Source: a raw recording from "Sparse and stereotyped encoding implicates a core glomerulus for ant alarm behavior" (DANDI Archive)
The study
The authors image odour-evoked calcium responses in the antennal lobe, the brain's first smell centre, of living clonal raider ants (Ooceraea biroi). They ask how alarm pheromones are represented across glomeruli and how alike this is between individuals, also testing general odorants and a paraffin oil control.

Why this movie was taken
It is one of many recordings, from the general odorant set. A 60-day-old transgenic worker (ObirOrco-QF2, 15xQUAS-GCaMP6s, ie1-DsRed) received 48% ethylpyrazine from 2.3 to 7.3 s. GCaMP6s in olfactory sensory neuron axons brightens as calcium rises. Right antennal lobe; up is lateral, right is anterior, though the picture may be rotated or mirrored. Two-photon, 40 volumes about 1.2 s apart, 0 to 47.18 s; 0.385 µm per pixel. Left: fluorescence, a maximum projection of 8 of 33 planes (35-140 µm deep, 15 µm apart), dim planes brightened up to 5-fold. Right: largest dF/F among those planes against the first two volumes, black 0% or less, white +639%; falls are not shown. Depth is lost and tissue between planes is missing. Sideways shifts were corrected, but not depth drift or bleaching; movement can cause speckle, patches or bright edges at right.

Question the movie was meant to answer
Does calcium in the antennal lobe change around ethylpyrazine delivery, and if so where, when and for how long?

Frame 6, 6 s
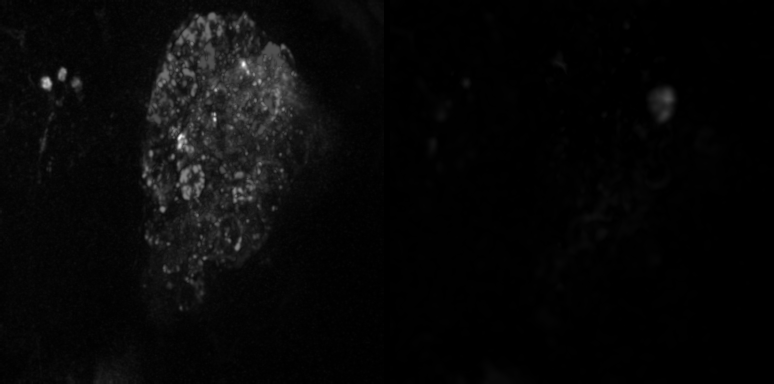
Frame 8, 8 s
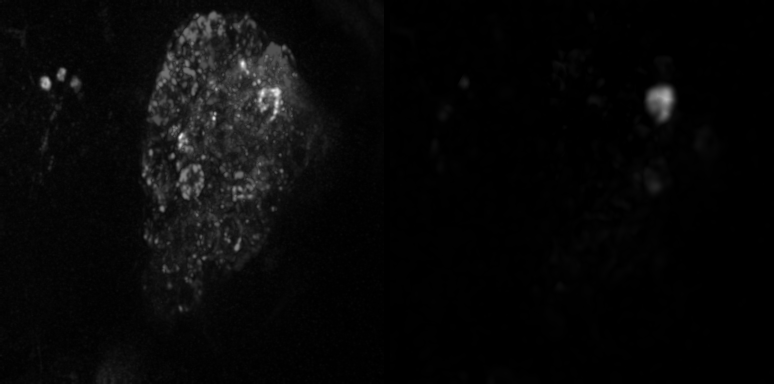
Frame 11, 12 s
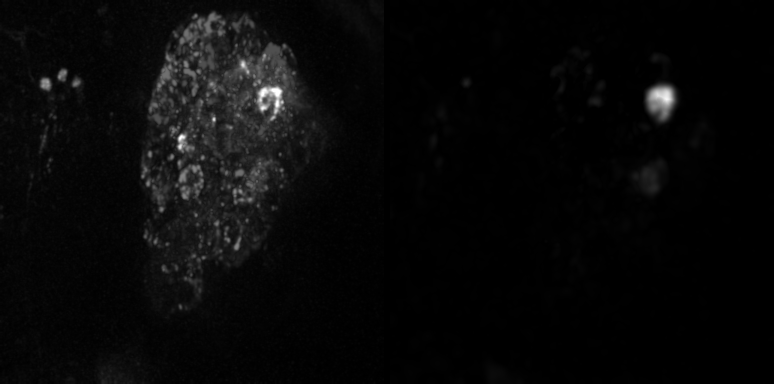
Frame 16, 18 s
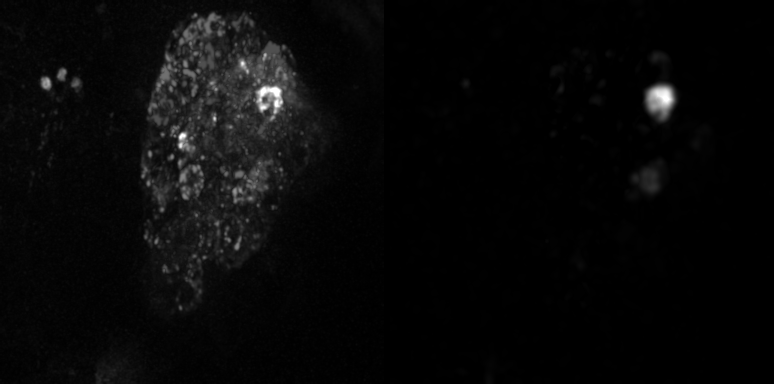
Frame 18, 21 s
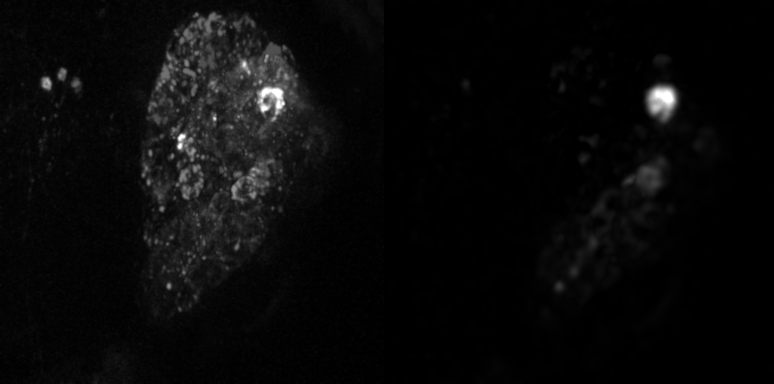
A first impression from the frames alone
Sensory input to one glomerulus lasts about forty seconds after a five-second odour pulse. Frames: dF/F is faint at 5 s, several-fold by 8 s, near its high through 25 s, about nine tenths of it to 44 s, and about three quarters at 47 s, long after the nominal offset at 7.3 s. Knowledge: GCaMP6s usually starts falling within seconds of the last spikes. Inference: calcium entry continues, through lingering ethylpyrazine, slow receptor unbinding or self-sustained firing. My notes say the same site largely recovers after isopropanol within one trial, which argues against slow clearance. Sensor saturation could hide a decline. If the firing itself persists, a brief cue would become a lasting state signal.

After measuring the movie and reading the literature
Ant smell input outlasts ethylpyrazine puff
In two of three ants, calcium in the nerve endings of one small smell centre stayed near its peak for about forty seconds after a five-second puff of ethylpyrazine, until recording stopped; why is untested, and leftover odour is the likeliest cause.

The decisive tests are missing: nobody gave an odour trace for these trials that I could find, and I had no lower dose, no spikes, no oil control and no matched second odour in the same glomerulus. The cause is therefore undecided.

What is seen is solid in the main movie. A five-second puff of ethylpyrazine switched on an anterior glomerulus, and calcium in its sensory endings was still 0.82 of peak when recording ended about forty seconds later. It was not simply held: it climbed until 23 s. Never-clipped pixels show the same course, and the fluorescence panel shows the same bright ring. The maximum projection inflates the percentage and could mix depths, but is unlikely to create this plateau. The exact peak and the final dip fall in frames with some movement.

Across recordings the persistence is clear in 3 of 4 ethylpyrazine movies, from 2 of 3 ants (ends 0.82, 0.93, 0.81). The third ant is ambiguous: one point ended at 0.72, a wider disk fell to about 0.41, and tissue moved strongly. The main responses to two other odours did fade: 4-methyl-3-hexanol in another ant dropped from 360% to 0.05 of peak, and isopropanol in this ant gave a small response at the matched site that vanished. However, some weaker sites stayed raised late in both control movies, and a weak lateral site persisted in the ethylpyrazine repeat. Specificity therefore holds only for the main responders, and these were not matched in strength or identity.

By inference, continued input is likelier than slow calcium removal alone, because calcium kept rising long after offset. But this late climb occurred in one ant only, and a few seconds of it are delivery lag. The input could be lingering odour, which I favour, or slow receptor termination. The presumed axons dimmed while terminals stayed bright in the main movie, hinting that sensor or terminals mask a decline; the repeat trial is less clear. The first reader's isopropanol argument does not exclude slow clearance of ethylpyrazine. Nothing supports self-sustained firing.

The source paper was not open. The group's follow-up plots general-odorant time courses for six glomeruli and, in what I read, mentions slow decline only for 3-hexanone. The nearest paper I opened shows minutes-long, receptor-specific firing in flies after half-second pulses and likens it to pyrazine ligands. What remains new is an ant example at calcium level, with a delivery effect not excluded. An odour trace, a dose series and sensillum recordings would decide.

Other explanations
1. Indicator near ceiling or slow calcium removal from terminals masking a falling input, about 24% as main cause. For: the presumed axon tail about halves while the terminals hold in the main movie; fly terminals keep calcium while firing adapts. Against: terminals fall normally from 360% in the 4-methyl-3-hexanol movie; a 306% response persists too. The tail evidence is mixed: in the same-ant repeat it first rises with the glomerulus (47 to 58%) and then falls to 28%. It is dim and may be blurred with the glomerulus.

2. Depth drift or movement giving a false plateau, about 3% for the main movie. Texture is fairly stable there, but correlation is 0.71-0.79 in most of the same-ant repeat and down to 0.53 in the third ant.

3. Display clipping, about 1%: unclipped pixels agree.

4. Self-sustained firing without odour or occupied receptor, about 2%: nothing here supports it.

Could projection have produced it? The maximum over 8 planes can mix glomeruli at different depths and switch between them, and it inflates percentages. It is unlikely to make one ring-shaped structure stay bright for 40 s in the fluorescence panel as well.

First reader's isopropanol argument: weak. At the site matched by eye isopropanol gave 41%, half gone by 15.7 s, 0.00 at end. That does not rule out slow clearance of a different chemical, and a weak response does not test saturation.

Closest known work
Nearest opened: PMC4735300, Boyle et al. 2016. In Drosophila a 0.5 s pulse of certain odorants gives tonic Or42b firing for minutes (methyl propionate nearly 220 s), specific to odour-receptor pair; it likens this to a class of pyrazine ligands in Montague et al. 2011 ('some supersustained'). Same: brief pulse, long odour-specific tail, pyrazines. Left as new: an ant, ethylpyrazine, calcium at one glomerulus; receptor and firing unknown.

PMC3116233, Montague et al. 2011: tried, not open. That its panel included 2-ethylpyrazine is my memory, unchecked.

PMC4994068 (opened): high doses prolong fly sensory firing for seconds; authors leave lingering odour versus intracellular cascade open.

PMC6581506 (opened): calcium in fly sensory terminals stays high while firing adapts, during ongoing odour.

PMC5960692 (opened): 'prolonged' post-odour class in fly sensory axons; most glomeruli reach baseline within a 20 s recording.

PMC11265976 (opened): same species, indicator and odour; no passage found on ethylpyrazine persistence.

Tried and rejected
Rejected as causes in the main movie: clipping and whole-lobe brightening (but rest-of-lobe fluorescence rises up to 26% in the third ant and falls to 0.76 in the same-ant repeat).

Not used as proof: fast-decaying sites in the third ant (ends 0.13 and 0.27, beside 0.72, 0.45 and 0.49), because of movement; the medial site in the main movie, because of the focus shift.

Measurements against odour specificity: in the isopropanol movie a site at (244,24) rose late to about 80% and was still about 0.6 of that at 40-47 s, and another, (244,93), peaked near 29-30 s; a brightest-150-pixel measure near the matched glomerulus ended at 0.74 of its small peak. In the 4-methyl-3-hexanol movie three weak spots (about 80-105%), one of them outside the main lobe at the picture's edge, stayed raised to the end in the plot. Drift may explain them, but they were not resolved. In the same-ant ethylpyrazine repeat a weaker lateral site also ended at 0.74, so persistence there is not confined to one glomerulus.

Matching glomeruli between ants is by eye. Trial order and intervals unknown.

